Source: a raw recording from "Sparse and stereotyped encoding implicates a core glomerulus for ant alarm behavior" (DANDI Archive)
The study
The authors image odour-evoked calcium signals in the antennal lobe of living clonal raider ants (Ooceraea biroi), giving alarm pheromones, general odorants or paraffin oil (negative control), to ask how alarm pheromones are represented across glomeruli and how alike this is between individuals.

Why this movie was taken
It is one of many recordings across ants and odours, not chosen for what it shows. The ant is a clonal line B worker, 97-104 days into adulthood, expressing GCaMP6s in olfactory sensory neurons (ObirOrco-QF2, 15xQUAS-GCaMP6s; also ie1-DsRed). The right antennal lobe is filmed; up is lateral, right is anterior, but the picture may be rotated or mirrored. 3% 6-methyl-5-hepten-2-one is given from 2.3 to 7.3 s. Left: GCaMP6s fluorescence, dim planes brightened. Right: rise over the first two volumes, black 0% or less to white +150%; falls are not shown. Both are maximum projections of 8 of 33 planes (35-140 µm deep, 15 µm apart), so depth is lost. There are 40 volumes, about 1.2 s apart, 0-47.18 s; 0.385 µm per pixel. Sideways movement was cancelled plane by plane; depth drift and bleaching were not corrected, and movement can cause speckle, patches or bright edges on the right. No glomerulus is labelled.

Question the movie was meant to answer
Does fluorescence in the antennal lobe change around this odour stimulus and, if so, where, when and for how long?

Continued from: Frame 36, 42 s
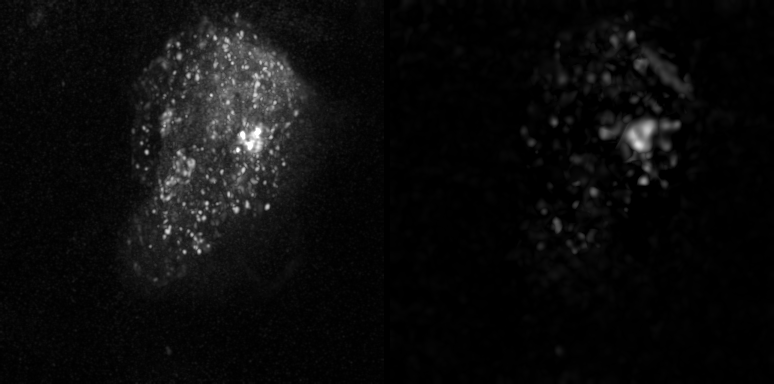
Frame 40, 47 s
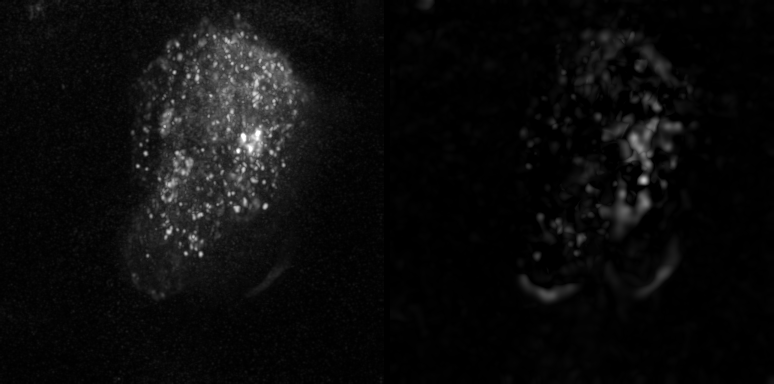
The brain probably keeps rocking in depth to the end of the recording, and the probable glomerulus alternates with it while slowly losing signal. The area narrows at 44 s as one limb of the outside band appears, fills again at 45 s as the limb vanishes, then narrows and dims at 46 s and stays so at 47 s, when fork, band and extension edge return together. A compact spot beside it, toward the extension, is brightest at 44 and 46 s, when the area is narrow. Terminals clearing and reloading calcium would not explain these linked reversals, so changed sampling is more likely; the faint extension edge at 46 s suggests the swing had already begun. The small patch on the glomerulus's inner side stays raised through these shifts; it could be neighbouring axons, but it is weak and very late.

The final dimming is therefore not a clean decay. Even so, when the lobe looks alike the glomerulus is lower: its rise averages about 68% at 45 s against more than 90% at 27 s, a fall beyond the slight fading of the whole lobe. Its terminals have probably cleared some calcium over those 18 s, and some signal remains almost 40 s after the ketone ended. This recording shows no clear odour-locked response, but movement could have hidden a small one, so it does not show that these axons ignore the ketone.

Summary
Olfactory sensory neurons in the ant's antenna send axons to glomeruli in the antennal lobe. An effective odorant makes them fire, calcium enters their terminals, and GCaMP6s brightens. At 0 s the lobe was at baseline. As the ketone arrived (2.3 s), patchy rises appeared together with a change in a structure outside the lobe, so the brain probably shifted in depth. One rounded spot peaked at 7 s and was gone by 10 s; weaker signal returned there at 21 and 25 s, when the tissue looked similar. A second rounded area, strongest at 8, 11 and 18 s, came and went with the extension's edge and became one limb of a forked patch, so it was probably displaced tissue. A third area, probably one glomerulus about 12 µm across, brightened slightly at 7 s, filled in at 12-13 s, stepped up at 19 s, was brightest at 27 s and then slowly declined, still raised at 47 s. Meanwhile the forked patch, an outside band and the extension's edge repeatedly appeared together, most clearly at 18, 23, 30, 34, 39 and 47 s, so the brain kept rocking between several depths. Most of the lobe showed no coherent sensory input.

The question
The movie answers this only partly. Fluorescence did change from about the time of odour onset, but mostly in ways that tissue movement explains. The clearest exception is the one probable glomerulus, raised strongly from about 12 s to the end. Its puncta kept their arrangement as they brightened, and it was about twice as bright at 17 s as at 10 s although the rest of the lobe looked alike, so I favour a real calcium rise over a depth offset. Its timing does not tie it to the odour: most of the rise came 5-20 s after the ketone stopped at 7.3 s. In two other recordings from this ant, a matching area also fluctuated: it brightened at about 19 s in another trial of the same ketone, and it was already bright before 4-methyl-3-heptanone and then faded. The spot at 7 s was better timed and its fall is not too fast for GCaMP6s, but it coincided with a shift, and about half its strength recurs when the tissue looks similar. I saw no clear odour-locked response and no sign of broad recruitment. Sparse input would not be surprising: two other alarm pheromones activate only a few of this ant's roughly 500 glomeruli (PMC11265976). Movement could have hidden a small response, and I had no paraffin oil recording to compare.

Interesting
1. One probable glomerulus stays raised for about 35 s, long after the odour, and varies in other trials of the same ant. Its axons are probably firing in slow, spontaneous bouts, though lingering ketone and a contribution from depth shifts remain possible. Three-dimensional registration with a calcium-insensitive marker in the same axons, plus long recordings without odour and repeated ketone and paraffin oil trials, would separate these.

2. The brain moves repeatedly, with the first clear shift near odour onset. I am fairly confident of the movement, but not of its cause: muscle contraction, haemolymph pumping or a reaction to the ketone are all possible. Only two volumes precede the odour and shifts at least as large recur long after it, so the coincidence is weak evidence. Faster single-plane imaging alongside video of the antennae and abdomen, across odour and control trials, could show whether the odour triggers it.

3. Bright puncta crowd the lobe before any odour. They could be axonal swellings with high resting calcium or accumulated indicator; I cannot tell which. A calcium-insensitive axonal marker and electron microscopy could distinguish them, and comparing younger ants would test whether they build up with age.

